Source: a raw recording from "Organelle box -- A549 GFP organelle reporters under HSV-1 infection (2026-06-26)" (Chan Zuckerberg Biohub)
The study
Live human lung adenocarcinoma A549 cells, each well carrying one GFP-tagged organelle marker, were left uninfected or given mCherry-tagged herpes simplex virus 1 (HSV-1) at MOI 3, and imaged by spinning-disk confocal every 3 h.

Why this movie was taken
It is one of 9 uninfected fields for the CLTA marker, for comparison with 32 infected fields (wells B6, C6). The collection pairs organelle reporters with infection; this field was not chosen for any event. Top left: GFP-CLTA, marking clathrin-coated vesicles, a maximum projection that may not span the full cell depth. Top right: label-free phase, one plane. Bottom left: viral mCherry, which fills infected cells, one plane; no virus was added here. Bottom right: Hoechst (DNA), one plane. Seven frames: 0, 3, 6, 9, 12, 15 and 18 h after virus was added to the infected wells. Scale 0.352 µm per pixel. Fluorescence is reduced in size, with fixed contrast and gamma 0.7; the brightest parts can saturate. Bleaching, drift and focus are uncorrected. Cells can move, divide or detach unseen between frames, and fields of one well may overlap.

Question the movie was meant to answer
Without virus, do the GFP-CLTA pattern, cell number and shape, and nuclei change over 18 h, and if so how?

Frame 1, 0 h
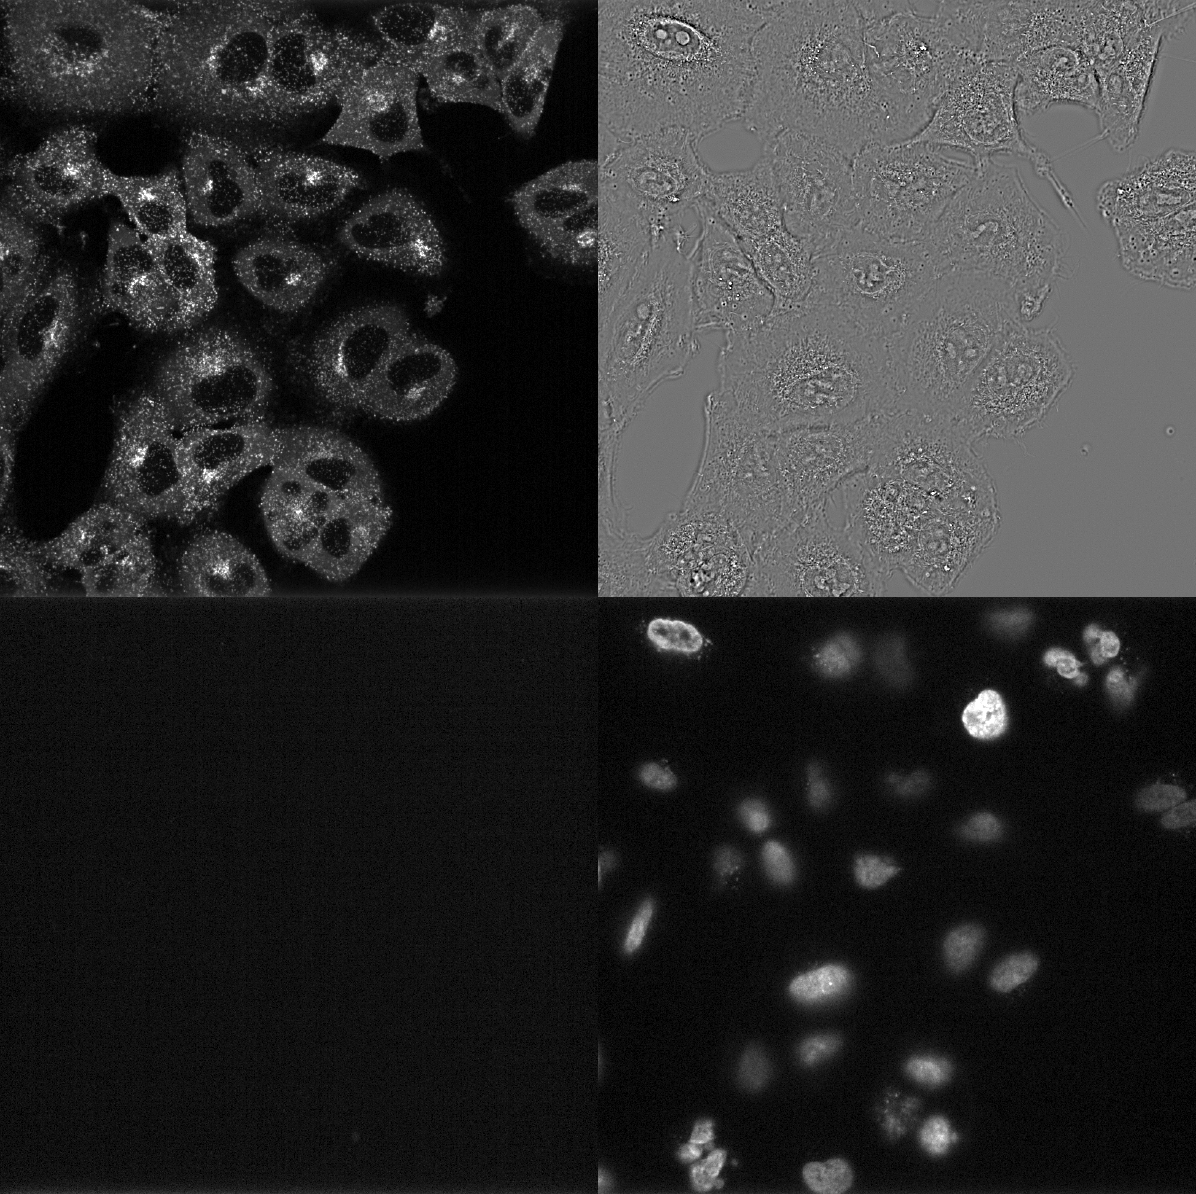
These A549 cells, a lung epithelial line, are at work sorting membrane. Clathrin light chain A binds the heavy chains of the three-legged clathrin triskelion, which assembles into coats that bud vesicles from the plasma membrane, trans-Golgi network and endosomes, then disassemble within a minute or so. At 3 h intervals the movie therefore samples the steady-state distribution of coats, not single budding events. This well supplies the baseline against which HSV-1 effects on trafficking, cell shape and nuclei can be judged.

At 0 h both expected clathrin pools are present: fine GFP-CLTA puncta scattered through the cells, probably coated pits and endosomal coats, and a brighter cluster beside many nuclei, probably trans-Golgi and recycling endosomes. Diffuse GFP between puncta fits unassembled clathrin plus blur, and nuclei exclude it. The cells are flat and spread in a loose, subconfluent sheet, with open ground to migrate or divide into. The viral mCherry channel is empty, as it should be.

Most nuclei are smooth ovals, and I see no clear mitotic figure. A few cells near the upper and lower edges hold lobed or fragmented nuclei while still spread, suggesting earlier faulty divisions rather than apoptosis. Hoechst brightness varies with focus and dye uptake, so it cannot be read as DNA content.

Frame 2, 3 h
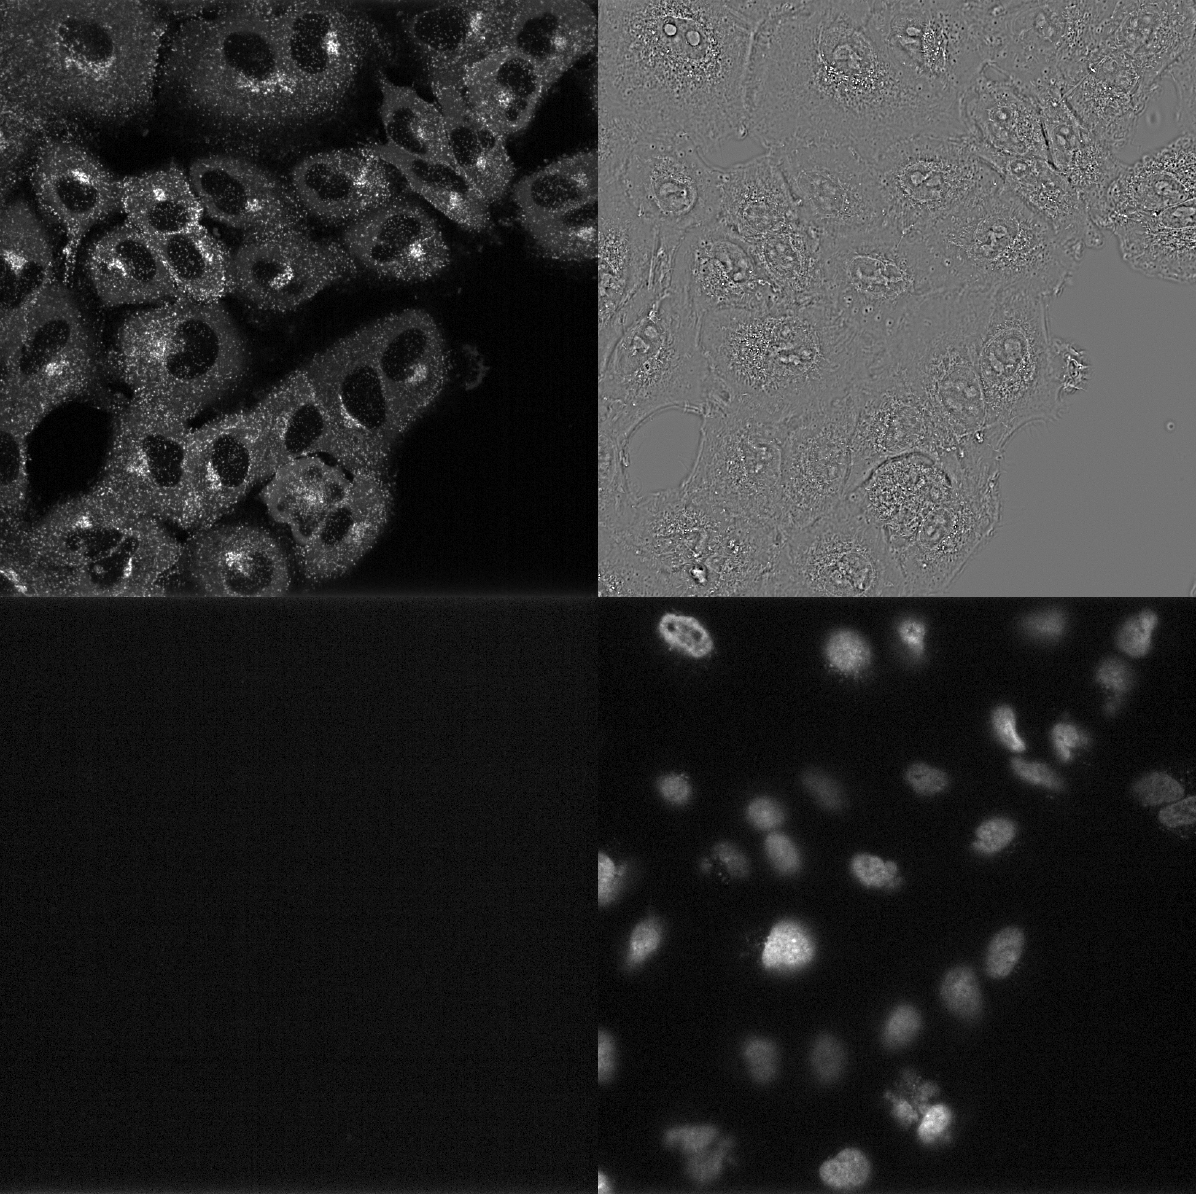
These uninfected cells keep migrating and closing gaps while their clathrin organization holds steady. In the upper-right group, the cell with the single bright nucleus, stretched between its neighbours at 0 h, is gone. Three compact cells now lie there, two with smaller, dimmer nuclei side by side; the third, lobed one probably moved down from the cells above. The group went from five nuclei to six, so the bright cell probably divided, though mitosis fell between frames and arrival from outside the field is possible.

Elsewhere, the leading pair at the open front has shifted around each other, one cell has moved up out of the lower cluster to join them, and the open space at lower left has narrowed. GFP-CLTA keeps its scattered puncta and juxtanuclear cluster throughout, suggesting coats are replaced as they disassemble. In the lower cluster, the cell with the most fragmented nucleus has drawn in to a compact body with a ruffled margin, while the lobed-nucleus cell at the lower edge stays spread. The compact cell keeps its clathrin spots and shows no blebbing, so old division errors still fit better than apoptosis, though contraction alone could not settle it. Viral mCherry remains absent.

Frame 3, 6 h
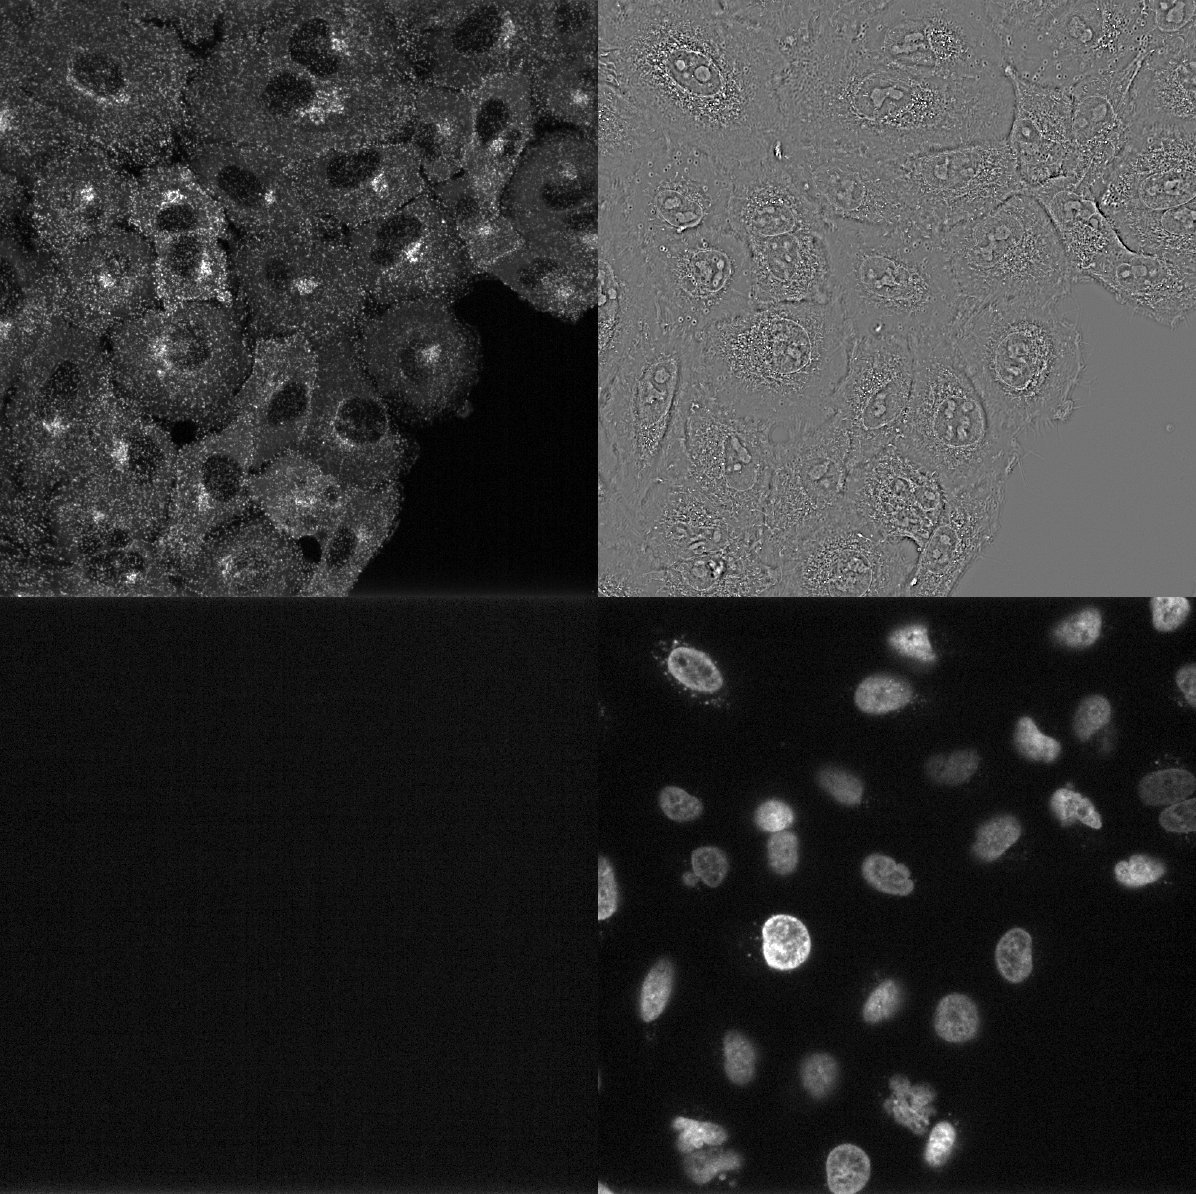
The uninfected cells are still spreading and migrating to close the sheet, probably by actin-driven protrusion. The oval gap at lower left has essentially filled, and the compact upper-right group has dispersed, with cells now covering the open ground below the binucleate-looking pair. A front cell has flattened into a disc with a broad rim. The compact, ruffled cell with the lobed nucleus has flattened, while a small gap opens beside its neighbour. I see no mitotic figure or death, and nuclear number is about unchanged, so movement and spreading account for the coverage.

GFP-CLTA keeps its scattered puncta and juxtanuclear cluster. Puncta do not thin out as the sheet spreads: over the cell-covered area they are detected more densely than at 3 h, at about 8.6 rather than 6.5 per 100 µm², probably because more of the cell surface is in focus. Only the flattened disc cell at the front looks sparse, possibly because its coats are spread over a wide, thin cell.

Nuclei look crisper throughout, fitting a focus change rather than chromatin condensation. Rimmed chromatin in the large central nucleus, and a small body beside another nucleus, perhaps a micronucleus, show that such features alone cannot diagnose infection.

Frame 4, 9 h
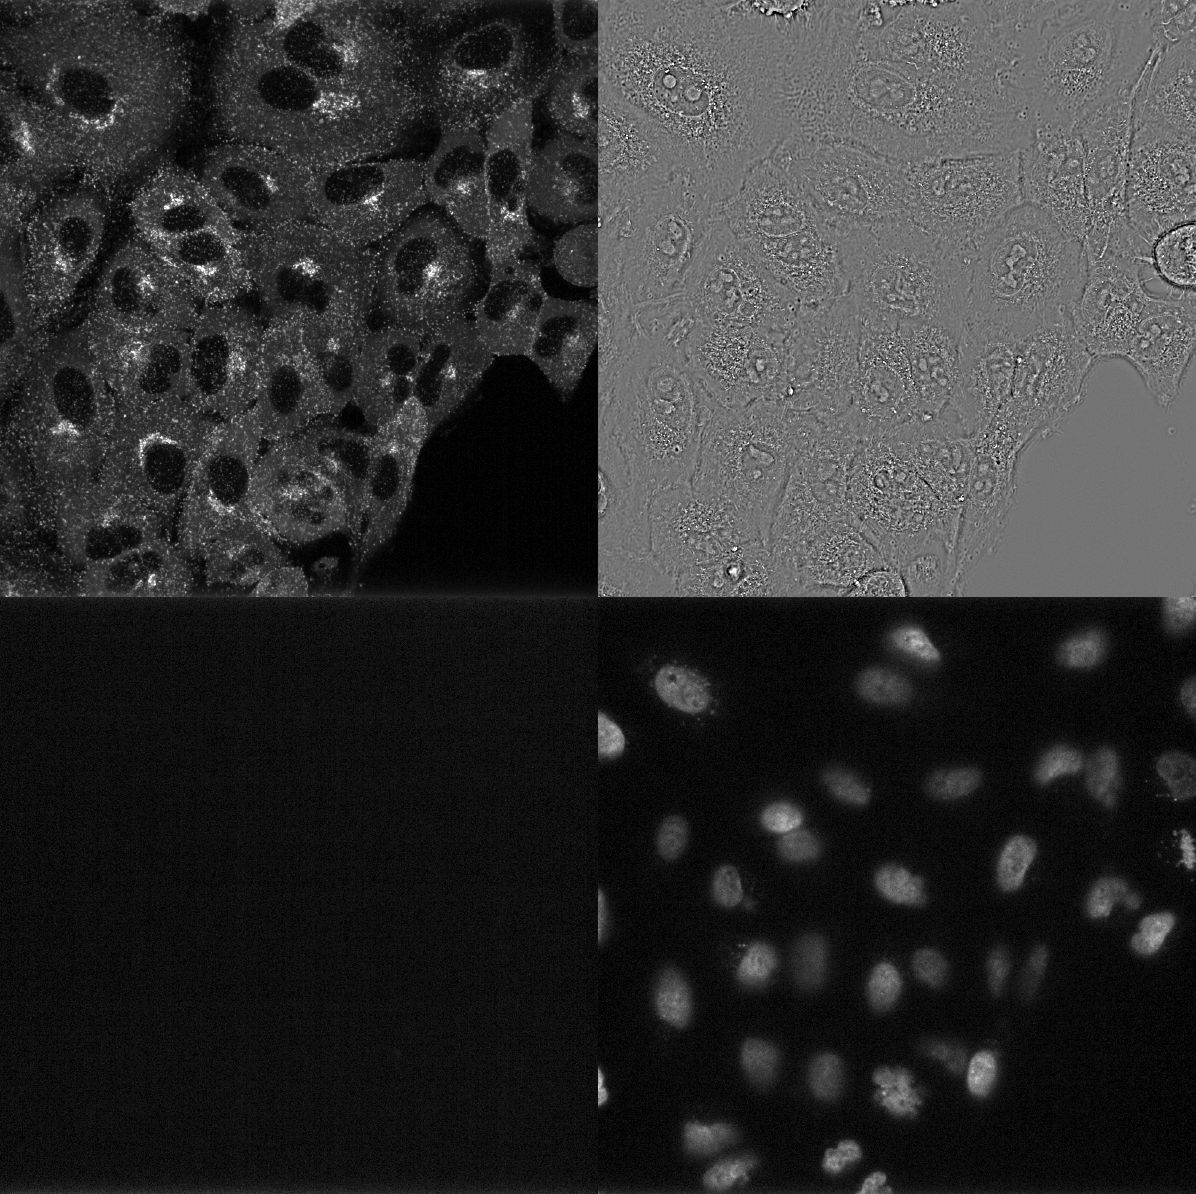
The cells are now dividing as well as migrating. At the right edge, one of two neighbouring nuclei has become a narrow bar of condensed DNA, probably a metaphase plate, inside a rounded cell held by thin retraction fibres. Its neighbour stays in interphase, suggesting that this close pair was two cells rather than one binucleate cell. The rounded cell shows mostly diffuse GFP-CLTA and no juxtanuclear cluster, which fits the Golgi dispersal known in mitosis.

Two smaller nuclei lie where the large central nucleus was, and two narrow nuclei lie side by side where the disc-shaped front cell had one. Each narrow nucleus already has a compact juxtanuclear GFP-CLTA cluster on its outer side, so the trans-Golgi and recycling compartments have probably regrouped after that division. A third division nearby is likely, as four nuclei have become seven. A fourth is probable at the lower edge, where two small, bright, irregular nuclei replace one round, rimmed nucleus and one cell is still rounded. The central nucleus's bright, rimmed chromatin, which I left unexplained at 6 h, was therefore probably late G2 or early prophase.

Interphase cells keep both clathrin pools; the fainter surface puncta and blurrier nuclei fit a focus shift. Viral mCherry remains absent.

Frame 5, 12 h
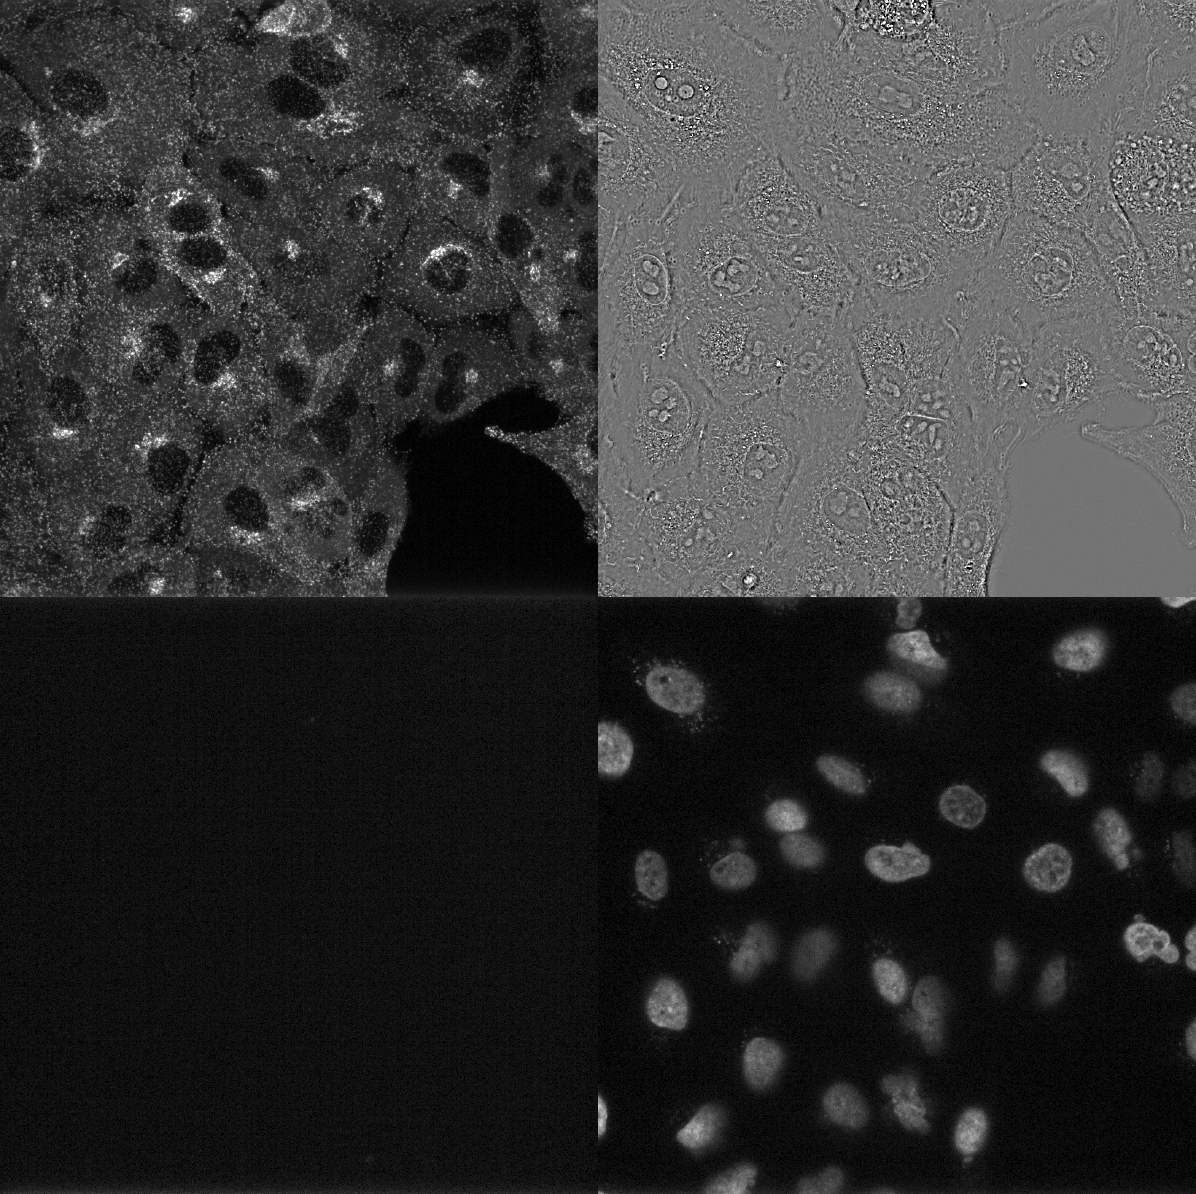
The cells are completing division and closing the sheet. The metaphase cell has left mitosis or the field, since neither its condensed plate nor its rounded body remains. Three dim interphase nuclei now lie at the right edge where there had been one beside the plate, so daughters are probably among them, but crowding prevents me from assigning them. The bright, lobed nuclei below are more likely the two irregular, bright nuclei that already lay side by side there at 9 h, shifted outward together, than new daughters.

At the front, the two narrow nuclei now sit farther apart, and each keeps the compact juxtanuclear GFP-CLTA cluster it had at 9 h. That supports two separate daughters moving apart with their trans-Golgi and recycling compartments already assembled. Beside the lobed-nucleus cell, the enclosed gap has filled and the lower front has advanced, while a pointed protrusion reaches into the open ground from the opposite side.

Finer, denser surface puncta and crisper nuclei support a focus shift at 9 h rather than coat loss. Two nuclei have become rounder with sharp chromatin rims, so they may be approaching division, though focus contributes. Viral mCherry remains absent.

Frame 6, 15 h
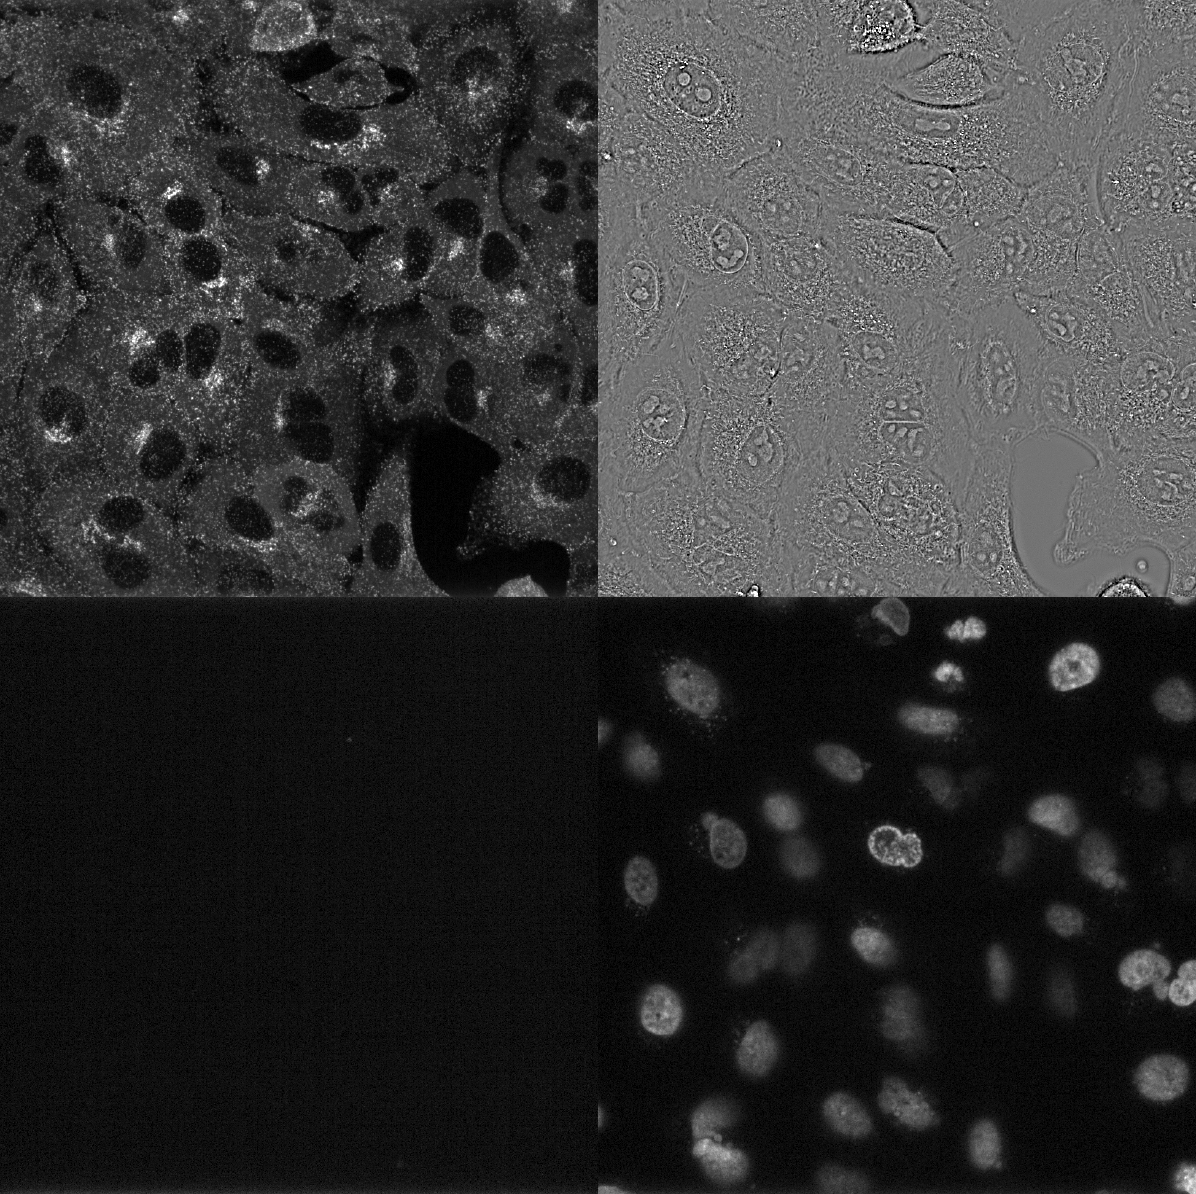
The cells keep dividing while the sheet keeps closing. Both nuclei that had rounded by 12 h are gone, and each place now holds two smaller nuclei in separate cells, so both cells probably divided between frames, supporting the earlier reading of approaching mitosis. In the upper group, one of two nuclei has been replaced by two small, condensed ones, probably newly formed daughters; the lower daughter's compact body, ringed by gaps, has yet to respread.

The central lobed nucleus now has coarse, granular chromatin packed along its rim. Its cell has pulled away from a neighbour and lost its juxtanuclear GFP-CLTA cluster, which fits late prophase with Golgi dispersal; early apoptosis is less likely but cannot be excluded.

Across the open ground, the pointed protrusion has broadened into a spread cell, leaving only a narrow channel. Interphase cells keep both clathrin pools, and viral mCherry remains absent, so this remodelling belongs to the normal cell cycle and migration.

